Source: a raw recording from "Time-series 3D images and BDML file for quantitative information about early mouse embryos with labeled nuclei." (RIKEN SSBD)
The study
Fifteen ICR mouse embryos with fluorescent histone H2B were imaged in 3D every 10 min for about 3.5 days from the pronuclear stage, to develop a method for segmenting nuclei. Eleven carry H2B-mRFP1; four, imaged under different conditions, carry H2B-mCherry.

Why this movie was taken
It is one of the four H2B-mCherry recordings: one living preimplantation embryo (Slc:ICR) in culture, with no treatment recorded. Grey is H2B-mCherry, marking chromatin (nuclei, mitotic chromosomes, polar-body chromatin); cell outlines are unlabelled. There are 11 frames, 8 h 20 min apart, from 0 h to 83 h 20 min after imaging began. Times are inferred from file numbers, and time since fertilisation is unknown. Only every 50th time point is included, so whole divisions can fall between frames and single nuclei cannot be reliably followed. Each frame is a maximum projection of 51 confocal planes 2 µm apart, so nuclei at different depths can overlap. Images were lightly smoothed and enlarged 4x to 0.2 µm per pixel; field 93 x 89 µm. Contrast is fixed (gamma 0.55, brightest spots clipped), without bleaching or drift correction.

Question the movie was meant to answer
Can nuclei be segmented in 3D through early development, and how do their number, size, brightness and arrangement compare between frames?

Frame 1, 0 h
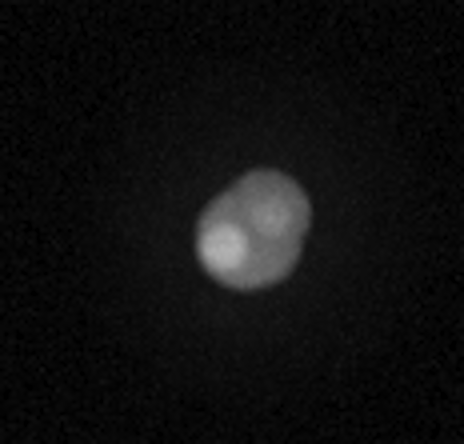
This is a living one-cell mouse embryo. After fertilisation, the maternal and paternal genomes sit in separate pronuclei that replicate their DNA and move toward the cell centre. At the first mitosis their envelopes break down and the chromosomes are shared between two blastomeres. The following cleavages divide a nearly constant volume of cytoplasm, before compaction and blastocyst formation. H2B-mCherry is incorporated into nucleosomes, so it reports chromatin amount and packing, and also how much tagged histone is available. The recording asks whether nuclei can be segmented in 3D as they multiply and change in size.

The embryo is probably in pronuclear interphase now. The two-lobed outline, about 20 by 25 µm, fits two pronuclei overlapping in depth, and their diffuse signal shows decondensed chromatin with no mitotic chromosomes. The larger lobe may be the paternal pronucleus, which is usually the bigger one in mouse, but nothing here marks parental origin. A compact round body about 10 µm across, roughly twice as bright as its surroundings, lies in the larger lobe, and a fainter one in the other. They are probably nucleolus precursor bodies: the other three H2B-mCherry embryos also carry a large bright body in the larger pronucleus and fainter ones in the smaller. In mouse zygotes the small precursor bodies of each pronucleus fuse into one large body (PMC6101414), and overexpressed H2B can enter nucleoli in cultured cells (PMC6165600), so this is perhaps free tagged histone rather than chromatin. The cytoplasm is almost dark, so most detectable H2B is nuclear.

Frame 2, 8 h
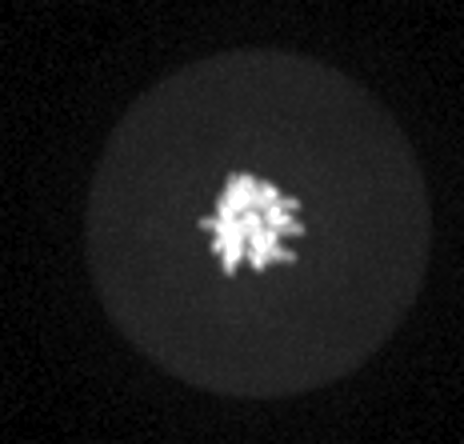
The zygote has entered its first mitosis: the two decondensed pronuclei have given way to one central cluster of condensed chromosomes, about 21 µm across, with separate arms projecting outward. This fits prometaphase, or a metaphase plate viewed roughly along the spindle axis. No separated daughter sets are visible, so anaphase has not begun. In other work, the parental genomes remain partly separate on a dual spindle at this stage, but this label cannot show that here.

Pronuclear envelope breakdown probably released unincorporated H2B-mCherry, so the cytoplasm now glows evenly and reveals a single, undivided cell about 68 µm wide. Continued synthesis of tagged histone could add to this. Condensation packs H2B densely and explains much of the chromosomal brightening, though greater incorporation may contribute.

The compact body seen at 0 h is no longer distinguishable. This fits a nucleolus precursor body, since nucleoli disperse into the cytoplasm when a cell divides (PMC11065130), and histone held in it may have joined the cytoplasmic pool; the bright chromosomes could still hide a remnant.

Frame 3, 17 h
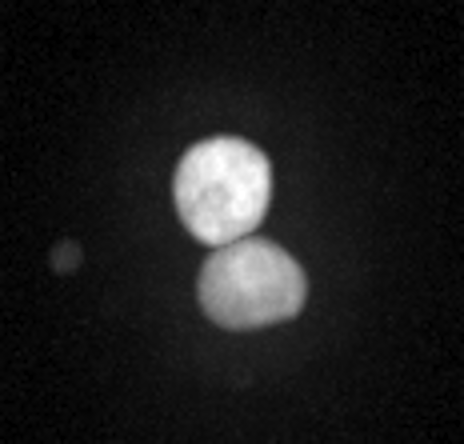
The embryo has completed its first nuclear division and is in interphase, most likely at the two-cell stage. The condensed chromosomes have been replaced by two smooth, rounded nuclei of about 20 µm, in which chromatin has decondensed and H2B-mCherry is spread throughout. Their centres lie only about 20 µm apart in projection, so the division axis was probably tilted in depth, which favours the end-on view suggested at 8 h. With cell membranes unlabelled, a binucleate cell cannot be excluded.

The cytoplasm has darkened, as expected if the rebuilt envelopes let nuclei re-import free histone. One nucleus is dimmer and smoother; it probably lies deeper, though unequal histone content is possible. The brighter one has patchy chromatin around a dim rounded region, possibly a nucleolus precursor body. In other mouse embryos, major genome activation occurs in this long second cycle, but H2B cannot report it.

A faint 7 µm body well away from the nuclei is probably polar-body chromatin.

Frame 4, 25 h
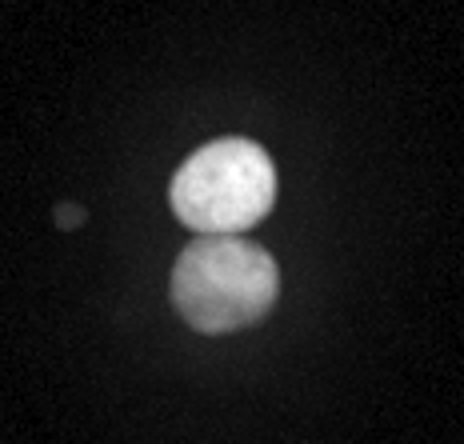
The embryo is still in interphase of its second cell cycle, with the same two decondensed nuclei about 20 µm across, dark cytoplasm and no condensed chromosomes, so neither has entered mitosis. Metaphase-like chromosomes were present at 8 h, so this cycle has probably lasted about 16 h. In other mouse embryos most of the two-cell cycle is a prolonged G2, during which the embryonic genome is strongly transcribed. These nuclei are therefore probably in G2, with replication finished, though H2B brightness cannot prove it.

Within the brighter nucleus, the broad dim region has given way to a finer texture with a few small dim spots, possibly nucleolus precursor bodies seen from a new angle. The dimmer nucleus remains dim, so depth and unequal histone content are still both possible.

The internuclear axis and the probable polar body turned together by roughly 15°, which suggests the whole embryo rotated rather than the nuclei migrating.

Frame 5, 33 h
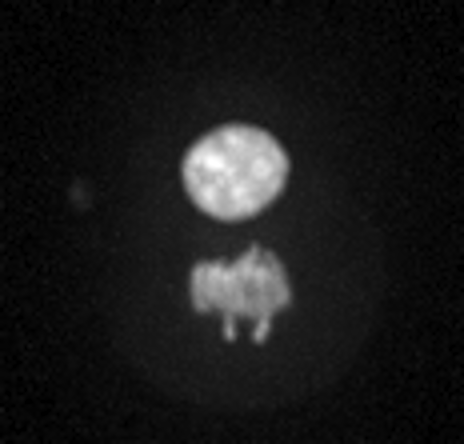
One nucleus has entered the second mitosis while its sister remains in interphase. The dimmer nucleus of 25 h has been replaced by condensed chromosomes in a ragged band about 20 µm wide with two rod-like arms projecting from one side, which fits prometaphase or a tilted metaphase plate. No separated daughter sets are visible. This blastomere's second cycle has therefore lasted about 25 h from metaphase to metaphase, long but in keeping with the extended mouse two-cell stage.

The faint rounded glow centred nearer the chromosomes is probably histone released at envelope breakdown and confined to that cell. With the asynchrony, this argues against the binucleate alternative, because nuclei sharing cytoplasm usually enter mitosis together.

The interphase nucleus is still about 20 µm across but now has several bright clumps, probably chromocentres of clustered pericentromeric heterochromatin or early prophase condensation. The condensed chromosomes remain dimmer than it, so depth or lower histone content still applies. The probable polar body has faded, perhaps through chromatin degradation, bleaching or a shift in depth.

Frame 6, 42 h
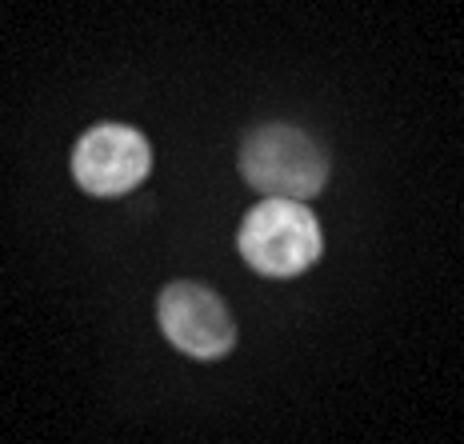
Both blastomeres have completed their second mitosis, and the embryo is now most likely at the four-cell stage, with four separate interphase nuclei and no condensed chromosomes. The nucleus still in interphase at 33 h must have divided within these 8 h, so the asynchrony was a lag, not an arrest. Which nuclei are sisters cannot be told from this interval.

The nuclei are now roughly 16 µm across, against about 20 µm before, or about half the volume each. This fits nuclear size scaling with the smaller cytoplasm that cleavage gives each cell. The dark cytoplasm again suggests that histone has been recovered into chromatin.

The two sharper nuclei have chromatin-poor areas bordered by brighter chromatin, probably nucleoli surrounded by heterochromatin. The other two are dimmer and blurred, which favours greater depth over low histone content and suggests blastomeres packed in three dimensions. A very faint patch near one nucleus may be the fading polar body, but its identity is uncertain.

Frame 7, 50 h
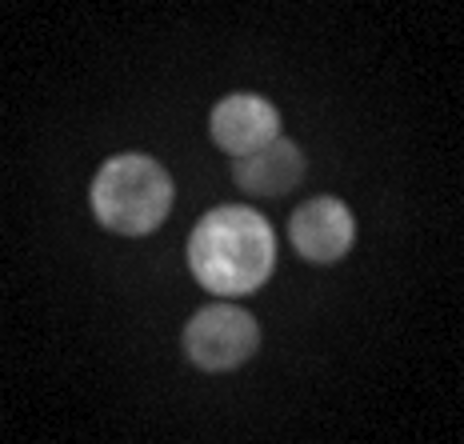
The embryo is partway through its third round of cleavage and is most likely at the six-cell stage. Six interphase nuclei are visible in two size classes: two about 17–18 µm across and four about 14 µm. The smaller ones have about half the volume, which fits two blastomeres having divided, giving four daughters, while the other two have not. A nucleus hidden in depth cannot be excluded.

The large nuclei are probably the two sharp ones from 42 h, slightly enlarged, as expected when nuclei import protein and replicate DNA through interphase. The brighter one has coarse bright clumps beside chromatin-poor regions, probably heterochromatin around nucleoli; early prophase is possible. The two-two split would follow if the lag seen at 33 h passed to one blastomere's daughters, but lineage cannot be traced here.

Several nuclei look dimmer than the brightest at 42 h, which could reflect tagged histone diluted by replication, bleaching or depth.

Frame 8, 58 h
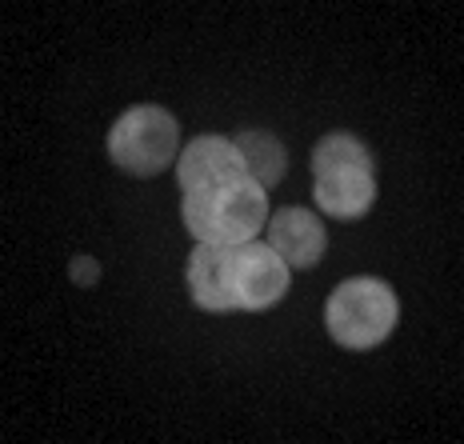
The embryo has finished its third cleavage and is probably entering the fourth. Ten or eleven interphase nuclei are present, up from six; the central profile is about 17 µm wide, wider than any single nucleus around it, and probably holds two. The others are about 12–15 µm across, the smaller ones with roughly 60% of the volume of the typical larger ones. This fits an eight-cell embryo in which two or three blastomeres have divided again, so divisions remain staggered. The two 17–18 µm nuclei of 50 h are gone and have almost certainly divided. If the earlier-dividing cells made their third division between 42 and 50 h and their fourth by now, their fourth cycle took less than about 17 h, against about 25 h for the second in the first blastomere to divide. Shorter cycles after the two-cell stage are usual in mouse embryos.

Several nuclei contain rounded chromatin-poor areas bordered by brighter chromatin, probably enlarging nucleoli. Mouse embryos typically compact around now, but without membrane label the nuclear crowding cannot show this.

A dim 7 µm body well away from the nuclei matches the probable polar body of 17 h, so its earlier fading was more likely depth or rotation than degradation.

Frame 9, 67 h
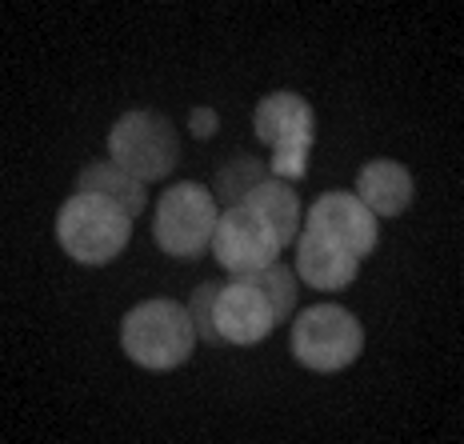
The embryo has largely completed its fourth cleavage and is now probably at or just past the 16-cell stage. About 16 interphase nuclei are distinguishable, up from at least ten, plus one blastomere in mitosis; overlap in depth makes this count approximate. That blastomere's chromosomes form a straight, bright bar roughly 12 by 6 µm, which fits a metaphase plate seen edge-on, with no separated daughter sets. If the total of 17 holds, at least one cell has already completed a fifth division, so the cycles remain staggered.

Nuclei range from about 11 to 14 µm, with little shrinkage since 58 h. The larger ones may be late in interphase or in larger cells. They are mostly dimmer, probably because tagged histone is being shared among more genomes, though bleaching and depth contribute.

In other mouse embryos, inner and outer cells now start to diverge, but this projection cannot assign position, and no clear cavity is evident. The probable polar body persists beside different nuclei, suggesting rotation or its own displacement.

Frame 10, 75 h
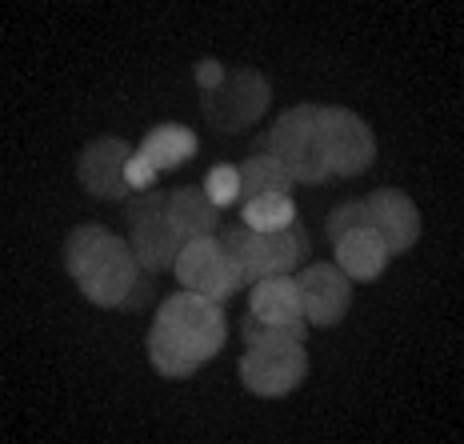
The embryo is well into its fifth round of cleavage, probably between the 16- and 32-cell stages. Roughly 25 nuclei can be distinguished, up from about 17, though overlap makes this uncertain. The metaphase plate of 67 h is gone, so that cell has probably divided.

Four compact, bright bodies about 6–11 µm long now stand out, seemingly as two close pairs. They are about as bright as the metaphase chromosomes at 67 h, so their chromatin is packed roughly as densely. They may be daughter nuclei in late telophase or early G1; one has a dimmer centre, which fits a re-forming nucleus. But in the closest pair one body has roughly twice the volume of the other, which does not suit equal sisters unless viewing angle explains it, so pyknotic nuclei of dying or arrested cells are as likely.

The other nuclei, about 10–13 µm across, are dimmer than before, while the probable polar body is about as bright. Since it does not replicate, this favours dilution of tagged histone over bleaching alone, allowing for depth. No clear nucleus-free blastocoel is evident.

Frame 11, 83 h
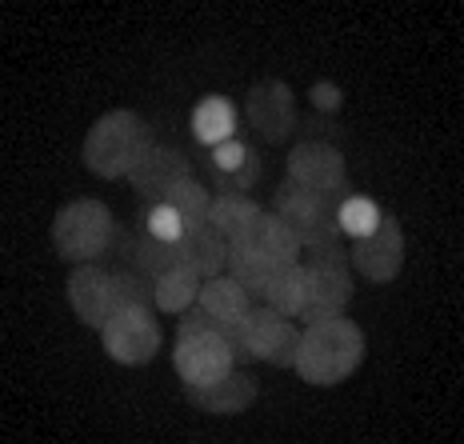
The embryo has continued its fifth round of cleavage and is probably near the 32-cell stage. About 30 nuclei can be distinguished, up from roughly 25, though overlap makes this approximate. Most are about 9–13 µm across and decondensed, and no metaphase plate is visible.

Four compact, bright bodies, about 6–10 µm across, are again present. Two remain close together and as unequal as the closest pair at 75 h, while the other two lie about 39 µm apart, too far for newly separated sisters. The same four probably persist as condensed nuclei of arrested or dying cells, though the second pair would have had to move nearly 30 µm apart, so fresh divisions cannot be excluded. They are rounder and somewhat brighter, while the surrounding nuclei have dimmed. Being so small, they seem to hold no more histone than their neighbours, so dense packing is enough to explain their brightness. In a sibling embryo, two similar compact nuclei also lie in nearly the same places at both times. No fragmentation confirms apoptosis here.

The nuclei still span about 70 µm, and no clear blastocoel is evident, so the embryo shows no sign of blastocyst expansion, although a small cavity could be hidden by nuclei above and below it. The probable polar body has shifted by over 20 µm, through rotation or its own displacement.

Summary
In this mouse embryo, cleavage divided one cell into many with little overall growth, and H2B-mCherry followed the chromatin. Decondensed pronuclei at 0 h, probably with histone-rich nucleolus precursor bodies, gave way to condensed first-mitotic chromosomes at 8 h. Two interphase nuclei were present at 17 and 25 h, and by 33 h only one had entered mitosis, so this long second cycle took about 25 h in that blastomere. Four nuclei followed at 42 h, six at 50 h, ten or eleven at 58 h, about 16 plus a metaphase plate at 67 h, roughly 25 at 75 h and roughly 30 at 83 h. Divisions were staggered, and later cycles were shorter. Nuclei shrank from about 20 to 9–13 µm, probably scaling with their smaller cells. Their signal rose strongly between 0 and 17 h, probably as tagged histone was made and incorporated, then weakened, probably as it was shared among replicating genomes, with bleaching and depth contributing. Four compact, bright bodies were present at 75 and 83 h. No blastocoel was evident.

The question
The movie answers the question partly. Nuclei are easily separated by eye from 17 to 50 h, and their number rises from two to six while their diameter falls from about 20 to 14–18 µm. From 58 h, and especially at 75 and 83 h, nuclei overlap in projection, so counts are approximate and inner or outer position is unknown. Interphase brightness is highest at 17 h and falls through 83 h, except in the compact bodies, but gamma, clipping and depth make this only a rough measure. Nuclei spread into a cluster about 70 µm wide. No segmentation result is shown, so whether they can be segmented in 3D needs the original stacks.

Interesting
1. The four compact bodies at 75–83 h may be condensed nuclei of arrested or dying cells. They are about as bright as mitotic chromosomes and seem to hold no more histone than their neighbours, so dense packing can explain them. One unequal pair looks alike at both times, and a sibling embryo keeps two similar nuclei over the same interval. Confidence is moderate, since recent divisions could look similar. The 10-min stacks would reveal their origin, and cleaved-caspase-3 or TUNEL staining in sibling embryos would test for death.

2. The lag between the two blastomeres at 33 h may have passed to their daughters, giving two large and four small nuclei at 50 h. The asynchrony is clear, but its inheritance is a guess. Tracking lineages across several embryos would test it, ideally with a cell-cycle reporter.

3. The bright body at 0 h, with a fainter one in the other pronucleus, is probably tagged histone held in nucleolus precursor bodies. All four H2B-mCherry embryos show this pattern, which a polar body lying over a pronucleus by chance would not give, and overexpressed H2B enters nucleoli in cultured cells (PMC6165600). Yet presumed nucleoli look dim from 17 h, so the histone may only accumulate there before it is built into chromatin. Confidence is moderate to high for the identity and low for the mechanism. A DNA dye and NPM2 staining of zygotes, with photobleaching of the bodies, would test both.

